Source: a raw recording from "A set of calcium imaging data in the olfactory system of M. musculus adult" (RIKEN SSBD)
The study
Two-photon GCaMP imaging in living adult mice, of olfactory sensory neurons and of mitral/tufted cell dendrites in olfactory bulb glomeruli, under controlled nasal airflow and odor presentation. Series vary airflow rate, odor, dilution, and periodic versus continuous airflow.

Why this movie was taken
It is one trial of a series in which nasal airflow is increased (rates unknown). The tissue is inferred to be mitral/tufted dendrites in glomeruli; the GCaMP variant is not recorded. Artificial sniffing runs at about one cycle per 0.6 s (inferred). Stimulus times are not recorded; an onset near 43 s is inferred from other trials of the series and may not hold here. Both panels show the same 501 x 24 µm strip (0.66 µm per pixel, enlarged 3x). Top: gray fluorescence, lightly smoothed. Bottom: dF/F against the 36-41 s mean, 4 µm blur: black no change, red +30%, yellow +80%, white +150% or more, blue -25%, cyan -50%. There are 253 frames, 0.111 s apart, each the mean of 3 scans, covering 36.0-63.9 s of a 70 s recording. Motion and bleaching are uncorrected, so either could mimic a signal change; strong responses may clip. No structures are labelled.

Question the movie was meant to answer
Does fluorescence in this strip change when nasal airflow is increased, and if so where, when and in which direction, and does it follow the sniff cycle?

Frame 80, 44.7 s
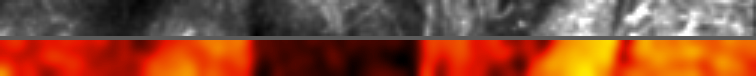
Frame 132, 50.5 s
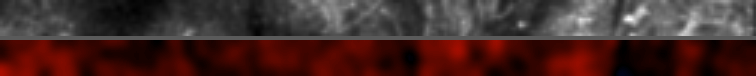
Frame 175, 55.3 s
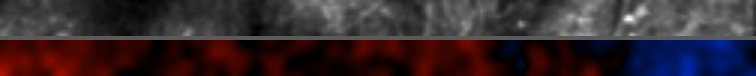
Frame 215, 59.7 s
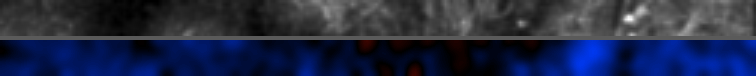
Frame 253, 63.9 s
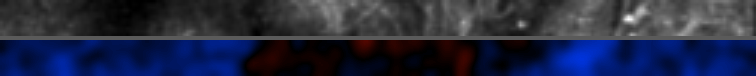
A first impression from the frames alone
Strip-wide late drop whose deepest points sit on fine processes that also change appearance. Seen: from about 56 s every territory goes below its 36-41 s average within one to two seconds, and most stay low to the end. Even the middle tufts fall, though they barely responded. The deepest negative spots fall on the fine bright processes beside the cleft and on the thick process beyond it. Those processes look blurred or faded after 55.9 s, while the band with the compact bright bodies at the cleft stays near rest. The drop is uneven: at 56.7 s the dim-end neuropil next to the middle tufts is still partly above rest. Inference: there are probably two layers, a small focus or position shift that hurts thin processes most, and possibly a real calcium fall from stronger-airflow offset, lasting inhibition or desensitised axons. Compact bodies staying level argues against simple laser loss or uniform bleaching. A real offset suppression across responding and non-responding glomeruli would be notable.

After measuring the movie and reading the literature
Late dimming splits by territory after an airflow response
In one recording of smell-relay dendrites in a mouse, the whole strip dims about 12 seconds after brightening, probably when a stronger nasal airflow ends; the five patches that had brightened stay dim, three of them also pulsing clearly less with each artificial sniff, while the one patch that hardly brightened recovers within seconds.

This is one trial without an airflow log, a calcium-insensitive marker, axial tracking or a repeat, so cause is inferred throughout.

Mitral and tufted dendrites carry a sniff rhythm here, 0.60 s throughout. At about 43.6 s most of the strip brightens and then adapts, presumably from stronger airflow. The question was whether the dimming after 56 s is biology or a focus shift.

The dimming is in the pixels. The strip goes from +3% to about -9% within some 1.5 s; 6 of 6 territories step down, the right end only just beyond noise, and 43 of 43 bright points dim. It is too abrupt for bleaching.

It has two phases. In the first two seconds the fall is near-uniform outside the tuft core and scarcely follows the onset response (partial r = -0.23). Later it does (r = -0.83; -0.77 after removing baseline brightness, which guards against offset dilution). All 5 territories that had responded stay low to the end; the single one that hardly responded is near rest by 63 s, and that recovery stops at its borders (+8.7 points inside, -0.4 outside).

The sniff signal, corrected for local brightness, falls to 0.57-0.71 of its early size in 3 of 5 responders with no overlap between blocks, and stays at 0.95 in the non-responder. Light loss alone would leave that ratio at 1. But left-centre overlaps its baseline (0.85) and the band right of the middle loses nothing (0.98), so this is not a rule for responders.

Two parts of the first reading fail. The bright bodies beside the cleft do dim, by 9% and 23%, and fine structure is as well preserved late as during the response (0.95 versus 0.93).

A movement layer remains likely early on: the uniform first fall, a barely responding dot 20% down, and a fitted shift in the middle territory that follows its dip. In-plane movement of that size predicts about 2%; axial movement cannot be tested in one thin strip. Scan averaging damps all epochs alike, blur only softens borders, and the excerpt's end hides whether responders recover.

The best reading, about 62%, is the end of the airflow step leaving excited territories below their starting calcium. Whether by adapted receptor input, inhibition or weaker airflow than at the start is untested. The nearest paper opened, PMC3027679, shows flow rate setting baseline firing in rat; the territory-specific undershoot is what remains. PMC13116878 shows airflow-dependent basal calcium in mouse; PMC3166066, where nerve block left bulb firing unchanged, argues for caution. The probable source paper could not be opened and may plot this.

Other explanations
1. Axial/position shift. About 20% as main cause; about 50% that it adds to the first two seconds. For: near-uniform initial fall; fitted middle-territory shift reaches -0.47 native px (0.9 um) at 58 s and relaxes to -0.26 as brightness recovers; the small dot (+1 to +3% at onset) falls 20-23%, and had already fallen 13% before the step. Against: in-plane shift of that size predicts 2% or less; structure correlation about 0.95, though this does not exclude a small axial move; the fit also reports false shifts during the onset response. Axial movement away from responsive dendrites could lower both brightness and sniff signal locally, and is not excluded.

2. Brain-state or haemodynamic change unrelated to airflow. About 12%. For: dim gaps and cleft also lose light. Against: fall comes about 12 s after onset and the lasting map follows onset response.

3. Bleaching or laser loss. About 3%. Against: abrupt; one territory recovers; brightness-normalised sniff signal changes unequally.

4. Display, blur or averaging. About 3%. The undetermined detector offset dilutes percentages where tissue is dim; brightness-controlled correlation and absolute gray-unit falls keep the result. Averaging 3 scans damps the 0.6 s rhythm equally in all epochs. 4 um blur softens borders but does not create them. The projected strip is a single thin scan, so it cannot exclude axial movement. The excerpt end hides later recovery.

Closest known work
Nearest: PMC3027679 (passages opened): rat mitral/tufted units under controlled nasal flow. Deodorised airflow alone changes firing in 12 of 45 cells, and spontaneous rate is lower at low than basal flow (24 vs 41 Hz). Same: flow sets baseline activity. Differs: spikes, conditions compared separately, no undershoot after a step and no glomerular map in the passages read. What is left as new: the below-baseline state after the step and its difference between neighbouring territories.

PMC13116878 (passages opened): awake mouse basal calcium map; plugging a nostril lowers it reversibly; cites Iwata 2017 for airflow responses in about 50% of glomeruli (axons) and 80% (mitral dendrites). Differs: plugging for 40-80 min, not a step.

PMC8059884 (passages opened): suppressive M/T calcium signals usually accompany reduced glutamate drive. Differs: odor.

PMC5719977 (passages opened): stronger mitral responses adapt more. Differs: adaptation during odor, not offset.

PMC4585128 (passages opened): after 30 s of odor, glomerular responses stay reduced for minutes, attributed to the periphery. Differs: tests later responses, not baseline.

PMC7378796 (passages opened): sniff-locking in GCaMP6f.

PMC6597857 (passages opened): artificial inhalation; clean-air responses and phasic suppression mostly in tufted cells.

PMC3166066 (passages opened): lidocaine on the olfactory nerve did not change bulb spontaneous activity - against a simple loss-of-input account.

PMC3398873 (opened): little relevant in passages found.

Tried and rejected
First registration script failed (library argument); replaced by a least-squares gain-plus-gradient fit, which recovered a known (0.5, -0.7) px shift as (0.53, -0.79). One summary script stopped on a format error after its step test; rest rerun.

Rejected: pure in-plane motion (2% predicted); uniform bleaching; compact bodies as a stable reference; offset dilution as the source of the late map (partial correlation).

Narrowed after block-wise retest: 'responders lose sniff drive' holds clearly in 3 of 5, not as a rule; left-centre overlaps its own baseline and right of middle is unchanged. 'Depth follows response' holds for the lasting phase only, not the first two seconds.

Not used: per-territory delay fits (54.5-56.9 s), too noisy for a propagation claim; circular-shift comparison, because both maps are smooth.

